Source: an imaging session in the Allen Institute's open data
# One film, shifting answers: a shared state helps predict which upper-layer neurons respond in mouse visual cortex

An excitatory neuron in the upper layers of this mouse's primary visual cortex looked like a poor witness. It had a favourite moment in a film, about half a second long, and it let that moment pass on roughly two showings out of three. But its failures were partly organised. When the surrounding population answered a scene as it had on some other showing, even one many minutes away, the neuron tended to repeat what it had done on that occasion too. The circuit's way of answering varied, and each variation lasted for seconds.

Late in the series, during a spell of restlessness, the circuit settled into a different pattern for minutes. It had briefly come close to that pattern nearly ten minutes earlier. The late activity was also displaced across the cortex, as if the mouse were looking elsewhere. The eye was not measured, so the shared state described here could lie in the gaze as well as in the brain.

## The circuit and the experiment

Excitatory neurons in layer 2/3 of primary visual cortex combine input from layer 4 and the thalamus with local excitation, strong inhibition and feedback from other areas. They send the result on to higher visual areas. Other work has shown that they fire sparsely and that their responses depend on what the animal is doing.

Here the calcium indicator GCaMP6f was confined to excitatory neurons expressing Cux2, a marker of the upper layers. The animal was a 100-day-old female, head-fixed on a running disc, watching films with no task or reward. Two-photon imaging followed six planes, 180 to 280 µm deep, in one column 400 µm wide, at about 12.7 frames per second. Over 76 minutes the mouse saw 28 clips once each, then one 81-second film 20 times in a row, then 27 more clips. Population activity peaked 0.14 seconds after a new clip began, as expected of a visual response. The pictures themselves were not available.

The column held 437 cell bodies once 49 duplicates, mostly cells seen in two planes, were set aside. Of these, 366 gave a clear calcium transient at least once every four minutes, and they are the cells described below. A clear transient is a fast rise of five times the noise and probably marks a burst of spikes. "Firing" here means such a transient, so isolated spikes will often have gone unseen. All measurements come from this one session in one mouse.

## Each cell has a few brief moments and misses most of them

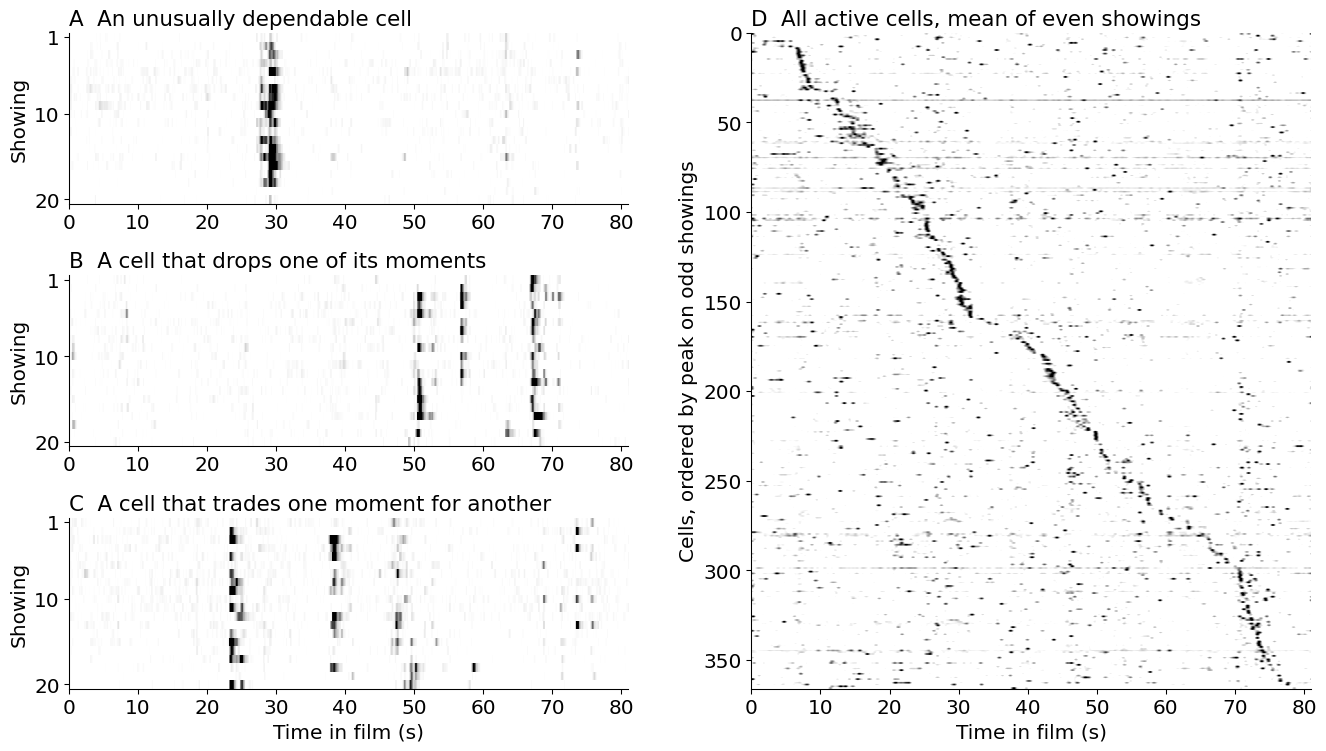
Panels A to C show three strongly responding cells on all 20 showings, with darker marks for more calcium. Panel D shows that the cells' preferred times cover most of the film and recur on showings that were not used to order them.

The median cell fired once a minute, and about 2% of cells fired in any given second. This scant activity was tied to the film in 326 of the 366 cells (89%), judged against time-shifted showings. The link survived removal of the glow from the surrounding axons and dendrites, called neuropil.

Call a "moment" a one-second stretch of film in which a cell fired on at least five showings. There were 539 moments in 254 cells, where chance would give about 24. Nearly half of those cells had just one. The average response at a moment lasted a median of 0.4 seconds at half height. The median moment drew a response on 7 of the 20 showings, and only 4% did so on 16 or more. A cell's responses to two showings correlated at a median of 0.11.

Together the cells were far more dependable. One second of population activity identified which of the film's 81 seconds was on screen 72% of the time, against 1.2% by chance. Neighbours had little in common: their average responses correlated at 0.02 whether they lay within 50 µm or more than 200 µm apart.

The probable cause of this sparseness is a high threshold. On this account, inhibition holds these neurons well below bursting, and only a close match between picture and receptive field carries one across. Such a cell will also be sensitive to small changes in its input.

## A cell's hits and misses follow the population's pattern

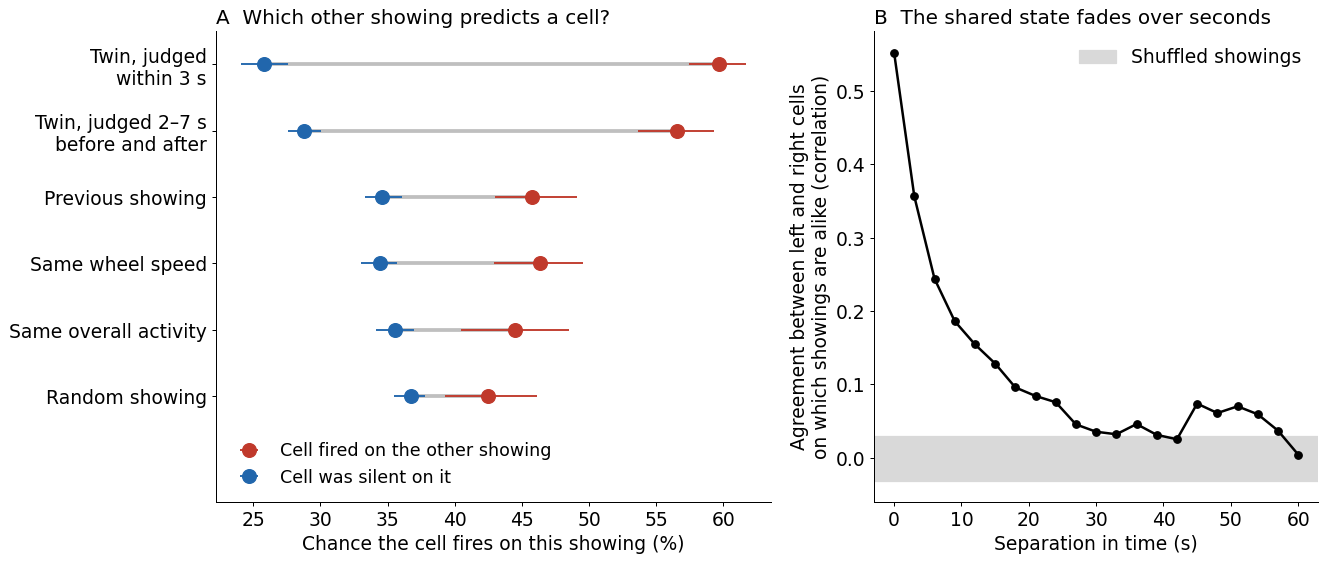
For any cell, moment and showing, the rest of the population points to a "twin". This is the other showing on which cells more than 100 µm away departed from their average response in the most similar way, within three seconds of that moment. The cell itself has no part in the choice.

If a cell had fired on the twin showing, it fired on the present one 60% of the time. If it had been silent on the twin, it fired only 26% of the time. Panel A compares this gap of 34 percentage points with the simpler explanations. The previous showing gave a gap of 11 points. The showing with the most similar wheel speed gave 12, the one with the most similar overall activity gave 9, and a random showing gave 6.

Twins did not need movement or closeness in time. With the mouse still on both showings, the figures were 56% and 24%. With twins at least five showings apart, nearly seven minutes, they were 56% and 28%. Twins defined only by clear transients, which neuropil is unlikely to mimic, gave 58% and 27%. Matching the cells' resting brightness, a stand-in for the plane of focus, gave 14 to 22 points, but twins kept a gap of 30 once brightness, movement and elapsed time were allowed for.

The effect is substantial but leaves much unexplained. The film alone predicted 9% of the variance in a cell's half-second activity on a held-out showing. Allowing the whole population to be louder or quieter raised this to 11%. Knowing which pattern the cells in the other half of the column had adopted raised it to 16%.

Some recurring condition common to the column therefore helps select which cells answer a scene. It may vary continuously, without distinct modes. The probable route is shared input that favours different cells on different occasions.

## The state lasts for seconds and acts on particular responses

Cells in the left and right halves of the column agreed about which showings resembled each other, with a correlation of 0.55 over three-second stretches (panel B above). Shuffled showings gave values within about 0.03 of zero. The left half also predicted the right half's verdict on other parts of the film. Agreement was 0.36 at a separation of three seconds and 0.15 at twelve seconds, with only a trace left beyond thirty.

The state thus outlasts the responses it shapes many times over. A twin chosen only from activity two to seven seconds before and after a moment still gave a gap of 28 points. A twin chosen from activity 40 seconds away gave 9.

One might expect such a state to make certain cells excitable for a while. There was little sign of that. When one cell had two moments between two and ten seconds apart, their strengths across showings correlated at just 0.06, compared with 0.03 for moments belonging to different cells. Beyond ten seconds, both values were about 0.01.

What varied was mainly the pairing of a cell with a scene. Xia and colleagues (2021, Nature Communications) found something similar across weeks, with separate film responses of one neuron changing largely independently. Here that independence is present within half an hour. It suggests a change in what reaches the cell, or in which of its inputs count. A change in the cell's own threshold should move all its responses together.

## Preferences largely held for nineteen minutes and then shifted

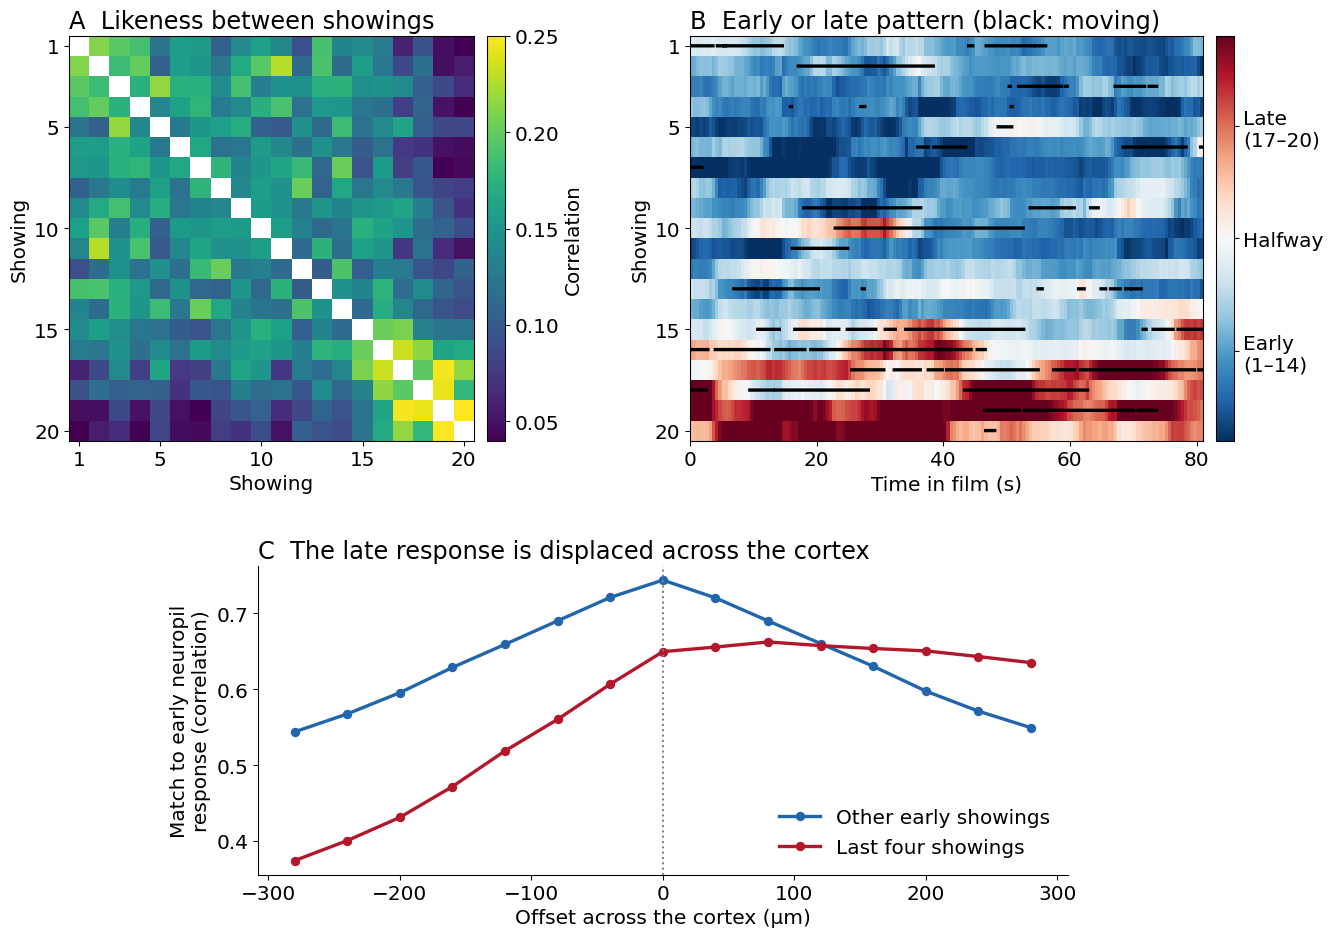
Across the first 14 showings, the population drifted little. Showings one or two apart correlated at 0.16, and showings eight or more apart at 0.15. The isolated bright squares in panel A are pairs, such as showings 2 and 11, that resembled each other more than either resembled its neighbours.

Then the mouse grew restless. It had moved for 13% of the first 14 showings, and it moved for 45% of the next five. The last four showings formed a family of their own, correlating at 0.22 with one another and 0.09 with the first 14. Of the 539 moments, 88 weakened and 32 strengthened. Random sets of four showings typically changed 25 moments, and never more than 89 in a thousand draws. A readout built on the early showings identified the second of film 75% of the time on other early showings, but 52% of the time on the last four. Among cells with a moment, 47% had the same best second in the first and second ten showings, against 55% for random halves, so most of a cell's instability came from showing-to-showing variation.

The change was specific. In the first figure, the cell in panel B dropped its response at 57 seconds after showing 13, while keeping two others for several showings more. The cell in panel C acquired a response near 49 seconds that was absent on the first 14 showings and present on all of the last four. A change of focus should affect all of a cell's moments alike. Resting brightness did shift by about 1%, but the late pattern was just as clear in the cells whose brightness changed least.

The late pattern persisted through showing 20, when the mouse was almost entirely still. Nor was it wholly new. In the first half-minute of showing 10, the clearest such excursion, both halves of the column went about two thirds of the way towards it and then returned (panel B above). A lasting synaptic change would not easily appear, vanish and reappear in this way. Some slow change may underlie the excursions, however. The first four showings were also somewhat distinctive, with 69 moments differing from the rest, and showings 8 to 14 lay about a sixth of the way closer to the late pattern than the first seven.

## The late pattern slid across the map of visual space

Neighbouring patches of this cortex view neighbouring parts of the screen. On early showings, the neuropil in each strip of the column best matched its own response on other showings. On the last four, it best matched what a strip roughly 100 µm away had done earlier, although the peak was broad (panel C above). The late response at one end of the column correlated at 0.69 with the early response at the other end, but the reverse pairing gave only 0.41. Among early showings, both pairings gave about 0.60.

This displacement ran along one axis and appeared in all six planes and on each of the last five showings. The cell bodies showed it too, less clearly. It also came and went with the excursion in showing 10. The probable cause is a shift of gaze, which would move the picture across the retina and hence across the cortex. What looks like a drifting code could then be unchanged cells viewing a displaced film.

## Movement doubles firing and brings out weak responses

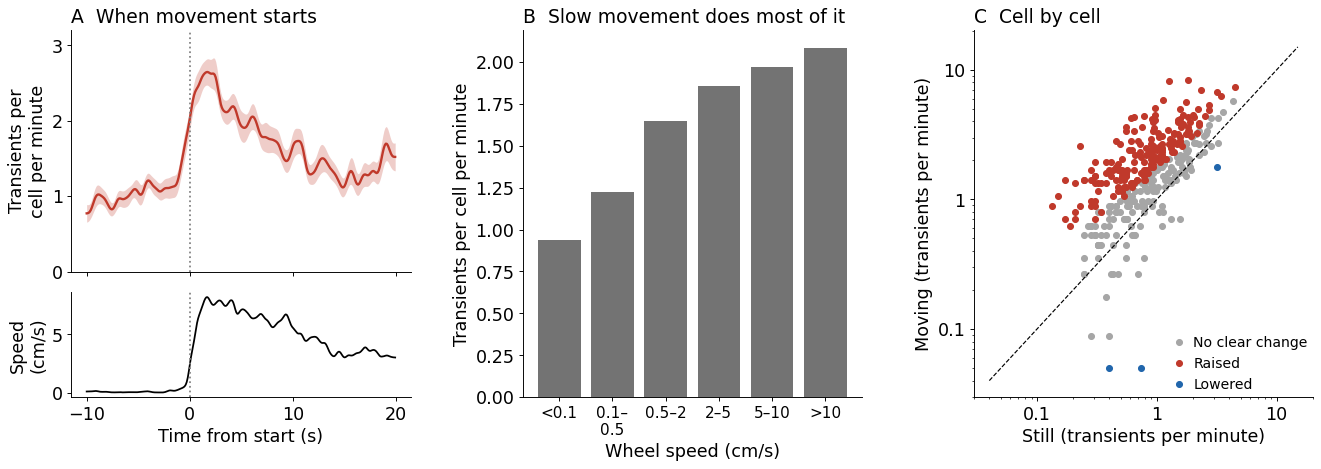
The mouse moved the disc faster than 2 cm/s for 15% of the session. Firing then doubled, from 1.00 to 1.95 transients per cell per minute, and it still doubled when the same parts of the film were compared. The rise was unchanged in the 344 cells that showed no sign of motion artefact.

The cells cared more about whether the mouse moved than how fast. Across 38 starts from rest, firing rose as the disc first stirred and averaged 2.5 times its resting level over the first three seconds (panel A). Creeping at 0.5 to 2 cm/s already gave more than half the full effect (panel B). Rocking the disc back and forth was as effective as travelling forward, at 1.97 and 1.99 transients per minute. In 18 long bouts, firing fell from 2.5 per minute at the start to 1.7 after ten seconds, although speed fell by only a tenth.

Suppressed cells were nearly absent. Movement significantly raised firing in 190 cells (52%) and lowered it in 3, fewer than the 9 expected by chance (panel C). Including smaller calcium events gave 11 lowered cells, still about chance. Cells this quiet leave little room to see inhibition, so weak suppression could have been missed.

Weak responses gained most in proportion. Before the late shift, movement raised firing 1.4-fold at times in the film that a cell favoured during stillness, and 2.5-fold at all other times. Those other times made up 98% of the film and held 63% of resting transients, but they took 88% of the added ones. The contrast applied only to clear transients. With small, noisier calcium events included, activity rose 1.6- to 1.7-fold at both kinds of time.

The additions were at least partly visual. Suppose a cell fired during movement at a point in the film where it never fired at rest. It then fired at that point on another moving showing 14% of the time, compared with 3% at other such points. The same test on resting showings gave 6% and 1%, so faint responses of this kind existed at rest too. Movement made the second of film little easier to identify, once the same scenes were compared.

A general lift towards threshold would explain this, since many near misses would become bursts while established responses had less room to grow. A favoured mechanism from other work is that VIP interneurons inhibit somatostatin interneurons and so release excitatory cells. That account is incomplete, because somatostatin cells can also become more active when a mouse runs during visual stimulation (Pakan and colleagues, 2016, eLife; Dipoppa and colleagues, 2018, Neuron). No interneurons were recorded here. The weak dependence on speed and direction suggests a signal of arousal or effort.

## The resting rate of firing barely changed

Repetition did little to tire these cells. With the mouse still, they fired 0.96 times a minute on the first showing and 0.97 on the later ones, compared with 1.02 during clips seen only once. The exception was the late pattern, in which resting firing was 21% lower for the same scenes. Individual cells kept their rank as busy or quiet between the opening and closing sets of clips, with a correlation of 0.79.

The background changed more. During the closing 24 minutes the mouse moved only 4% of the time, down from 19% in the opening set. In still periods, neuropil fluctuations at 1 to 4 Hz, shared across the column, carried 76% more power than at the start. Whenever the mouse moved, they returned to the same low level as before. This resembles the slow synchronous activity of a drowsy cortex, although the clips also differed between the two periods. Resting firing nonetheless stayed at 1.04 transients per minute, compared with 0.99 at the start. One guess is that inhibition tracks the larger swings of excitation closely enough to keep bursts rare.

## What might the hidden state be?

My best guess is the position of the eye. Head-fixed mice make saccades, often together with attempted head movements (Zahler and colleagues, 2021, eLife). A new direction of gaze would put a different part of the picture in every receptive field at once. Each cell would gain some moments and lose others, and a return to an earlier direction would bring back the earlier pattern.

The displacement supports this for the late pattern, but evidence for the briefer fluctuations is weaker. Body movement might be expected to reset gaze. Showings that resembled each other did tend to stay alike for longer when the mouse kept still, but that difference was within statistical uncertainty.

Arousal is the other main candidate. Sadeh and Clopath (2022, eLife) showed that changes in pupil size and running can pass for drift in film responses. Here, showings matched for slow neuropil fluctuations or for time since the last movement gave gaps of only 8 and 13 points, against the twin's 34. Those are crude stand-ins for the pupil, and feedback from other areas or recurrent activity within the column also remain possible.

Whichever it is, an average over 20 showings blends different responses that this circuit gave on different occasions. A neuron that seems to answer its scene a third of the time is, in part, answering under conditions that its neighbours also register.

